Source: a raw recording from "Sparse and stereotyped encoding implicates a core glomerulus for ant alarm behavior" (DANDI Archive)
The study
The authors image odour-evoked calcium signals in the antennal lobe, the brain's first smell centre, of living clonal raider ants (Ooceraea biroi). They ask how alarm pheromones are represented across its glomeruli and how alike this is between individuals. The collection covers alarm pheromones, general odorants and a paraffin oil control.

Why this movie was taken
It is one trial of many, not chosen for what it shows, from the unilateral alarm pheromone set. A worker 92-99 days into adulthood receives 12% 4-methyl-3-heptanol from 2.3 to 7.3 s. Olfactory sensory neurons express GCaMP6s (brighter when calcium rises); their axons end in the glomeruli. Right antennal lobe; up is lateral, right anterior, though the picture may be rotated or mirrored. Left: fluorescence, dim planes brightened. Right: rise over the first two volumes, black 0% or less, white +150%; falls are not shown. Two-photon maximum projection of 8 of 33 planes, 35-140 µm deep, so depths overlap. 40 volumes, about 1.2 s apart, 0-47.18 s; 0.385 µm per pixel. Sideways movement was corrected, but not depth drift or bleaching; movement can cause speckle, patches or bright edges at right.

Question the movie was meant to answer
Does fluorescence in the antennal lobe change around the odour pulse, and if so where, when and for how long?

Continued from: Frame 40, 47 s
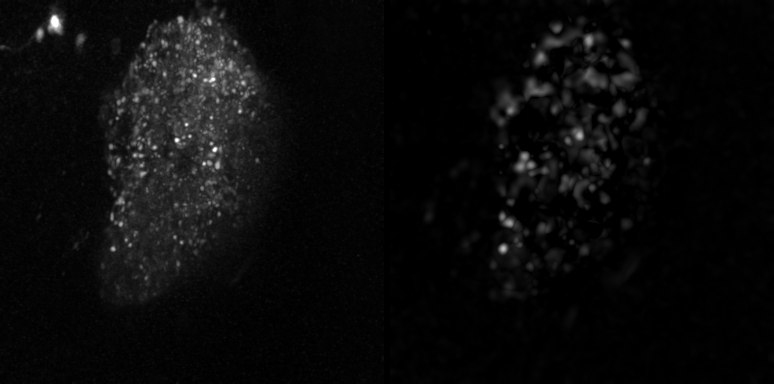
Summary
Olfactory sensory neurons carry odour signals from the antenna to glomeruli. When they fire, calcium enters their terminals and GCaMP6s brightens, so this movie reports input to the lobe. At 0-1 s the lobe was near baseline, apart from one broad patch already rising before odour. Scattered rises appeared by 4 s, during the pheromone pulse. A marginal patch peaked at 6-7 s, had dimmed by 8 s, then flared at 11, 15-16, 18 and 23 s and was barely visible at 24 s.

A horseshoe about 10 µm across, mid-lobe, behaved differently. It appeared at about 10 s, grew smoothly to an average rise near 50% at 13 s and then declined slowly, to about half by 38 s and a quarter by 47 s. It was modulated by movement but kept its rise when other patches collapsed.

Upper-lobe rises kept coming and going, with broad flares at 33, 39-41 and 44-47 s. Structures outside the lobe also changed, and the whole lobe brightened by only about 2-3% in any flare while dimming about 8% over the trial. Brain movement in depth, probably with pulsation and a lasting offset, explains most of these wider changes.

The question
Probably yes, at one site. The horseshoe starts to rise about 1-2 s after the valve closes, 6-7 s after it opened, peaks at 13 s and fades over about 30 s. A second 4-methyl-3-heptanol trial in this ant shows the same shape, onset and peak; another ant given this odour shows a site in a similar part of the lobe rising at 10 s and then fading slowly; and a 6-methyl-5-hepten-2-one trial in this ant lacks the horseshoe. Clear responses to 4-methyl-3-hexanol in a further ant also peak after closure and decay slowly. A delayed, odour-evoked calcium rise in one glomerulus is therefore the best reading, although no paraffin oil trial was compared.

The scattered rises, though they begin within the pulse, do not follow it. The marginal patch swings with the whole lobe and also appears with 6-methyl-5-hepten-2-one, so movement shapes it strongly; a calcium rise shared by both odours may lie beneath. Other modest responses could be hidden.

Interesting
1. A single clear site fits earlier work, in which alarm pheromones activated only a few of about 500 glomeruli in this ant, one of them responding to the alcohol 4-methyl-3-heptanol but not to the ketone 4-methyl-3-heptanone (PMC11265976). The horseshoe might be that "panic glomerulus, alcohol", but this is a guess. Matching it to the gap between hemi-lobes and testing 4-methyl-3-heptanone would check it.

2. Why does the response start after the valve closes? Slow delivery of odour to the antenna, gradual recruitment, or an off-response could each explain it. Measuring odour arrival with a photoionisation detector and varying pulse length would separate them.

3. The first widespread shift coincides with the pheromone, but lobe-wide rises also begin during the first seconds of other trials. Alarm arousal might move the brain; settling after scanning starts is as likely. Paraffin oil trials and a calcium-insensitive marker would tell.

4. Bright bodies and a thin process lie outside the lobe. Sensory neuron cell bodies sit in the antenna, so these could be off-target expressing cells, stray axons or autofluorescent tissue. The published GCaMP6s line also carries a DsRed marker (PMC11265976), which could contribute if it leaks into this channel. Identity is very uncertain; antibody staining for GCaMP and imaging ants without the transgene would test this.

